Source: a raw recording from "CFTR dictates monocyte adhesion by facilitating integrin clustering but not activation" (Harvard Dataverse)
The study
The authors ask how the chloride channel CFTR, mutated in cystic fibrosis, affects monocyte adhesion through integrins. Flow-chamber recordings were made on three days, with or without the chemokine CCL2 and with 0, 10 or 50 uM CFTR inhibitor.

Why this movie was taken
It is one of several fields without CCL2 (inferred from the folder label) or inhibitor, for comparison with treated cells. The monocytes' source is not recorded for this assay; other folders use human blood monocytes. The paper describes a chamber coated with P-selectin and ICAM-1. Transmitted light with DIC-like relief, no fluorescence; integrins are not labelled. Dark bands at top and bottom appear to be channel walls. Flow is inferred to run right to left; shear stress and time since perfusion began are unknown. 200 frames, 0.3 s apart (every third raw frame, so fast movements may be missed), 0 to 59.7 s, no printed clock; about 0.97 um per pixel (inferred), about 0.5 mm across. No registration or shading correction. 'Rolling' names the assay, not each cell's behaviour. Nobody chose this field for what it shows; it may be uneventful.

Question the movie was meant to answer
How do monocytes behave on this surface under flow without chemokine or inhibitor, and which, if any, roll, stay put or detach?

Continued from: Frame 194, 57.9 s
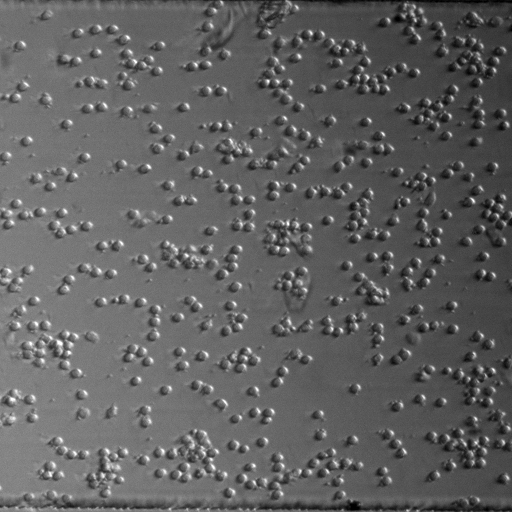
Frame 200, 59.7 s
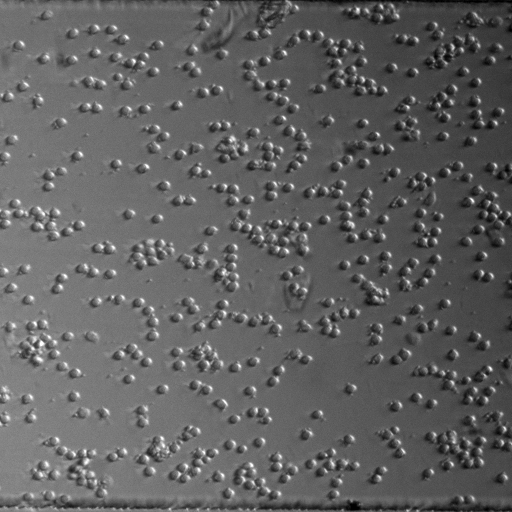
Several rafts end the minute partly recaptured rather than arrested. The heap near the lower wall came apart: its core slid about 35 µm, mostly between 58.2 and 59.1 s, then crept only a few micrometres as a tight, probably stacked clump beside slower cells. Its other members fell behind as separate groups. Two rafts farther from the wall slid about 40 µm. One settled into a flatter group, and the other packed against residents that moved under 10 µm. Most cells left the fixed structure, though a few remained. Near the downstream edge, a loose cluster compacted while moving only about 20 µm, so packing can precede any release.

Isolated monocytes mostly crept 1–8 µm in 1.8 s, with occasional longer moves, while an angular cell and a few others stayed put. Without CCL2 or inhibitor, most cells here show weak, reversible tethering, with neighbours aiding capture and occasional stable holds. Averaged over 45 well-isolated creeping cells, features at the leading rim, where attached bodies come and go, recur after about 30–35 µm of travel, close to one cell circumference. That supports forward rolling, although few single cells show a clean turn. None visibly spread, and integrin bonds could not be tested directly.

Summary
Monocytes on this surface are held weakly and unevenly. Over the minute, most isolated cells crept downstream, typically at about 1.5 µm/s and rarely above 5 µm/s. Their motion was stop-and-go: about 40% of 0.3 s steps were no larger than measurement noise, while the 5% of steps over 2 µm made up about a third of the distance. In other leukocytes such small jumps follow the breaking of a load-bearing tether (PMC4928115), so this fits P-selectin bonds failing and re-forming. Cells also gathered into rafts that held, packed, lunged and were often caught again beside slower neighbours. At 14.1 s a raft piled up at a fixed structure; by 15.3 s it was about 190 µm downstream, peaking near 500 µm/s, too fast for rolling. At 21.0–23.1 s, 30.6–31.5 s and 55.2–57.9 s, rafts slowed among resident cells and released again. Stacked cells probably had few floor bonds and felt more drag, but a raft that seemed to regain the floor near 48.9 s still broke loose by 51.0 s. Arrivals slightly outpaced losses, from about 370 to about 420 detectable cells. A small minority stayed fixed throughout, and no cell visibly spread or polarized.

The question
The movie answers most of this. Without CCL2 or inhibitor, most isolated monocytes show slow, rolling-like displacement, clear within 4.5 s and still present at 59.7 s. Features at the leading rim recur on average after about 30–35 µm of travel, near one circumference, which supports true rolling, although few single cells show a clean turn. Pauses are common but rarely lasting: roughly a fifth of isolated cells barely move in any 3 s, yet only about 20 positions stay occupied all minute, including an angular cell in the lower centre and the core of a clump above centre. Detachment is common, mostly in rafts (14.7–15.3, 20.4–23.1, 30.6–31.5, 40.5–41.4 and 55.2–57.9 s), and often followed by recapture. Another field without CCL2 from the same day behaves alike (median 4.0 µm in 3 s, against 4.5 µm here). One CCL2 field does not: about 73% of its isolated cells moved under 1 µm in 3 s, against 15% here, and about 200 positions stayed occupied. One field with CCL2 and 50 µM inhibitor fell between (37%), but its cell density differed, so the CFTR effect needs replicates. Held cells in the CCL2 field also stayed compact, so lack of spreading does not exclude integrin-mediated arrest.

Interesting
1. Resident monocytes often outlasted collisions that carried neighbours away, while briefly braking arriving rafts (21.3–22.8, 30.9–31.5, 57.3 s). Cell–cell capture may enlarge apparent adhesion. The pattern is fairly certain, the molecules unknown. Blocking L-selectin or PSGL-1 and lowering cell density would test it.

2. Rafts moved by stick-slip, often packing before release. Drag may concentrate on few floor bonds. Confidence is moderate: some packed clumps released late or not at all, and arrivals often confuse cause. Stepped shear with faster, depth-resolved imaging, plus floor-contact imaging, could separate load-driven from chance release.

3. The same few sites held cells for the whole minute, and several of these cells are irregular or carry small bodies. They could be damaged, platelet-bearing or nonspecifically stuck cells that seed clumps and would be miscounted as integrin arrest. Equally, P-selectin alone can extend integrins near engaged PSGL-1 in neutrophils, within a second (PMC9692129), so some could be genuine integrin holds without CCL2. The holding is certain, the cause a guess; one smooth cell also held at 38.4 s. Viability dye, CD41 staining, integrin-blocking antibodies and uncoated chambers would distinguish these.

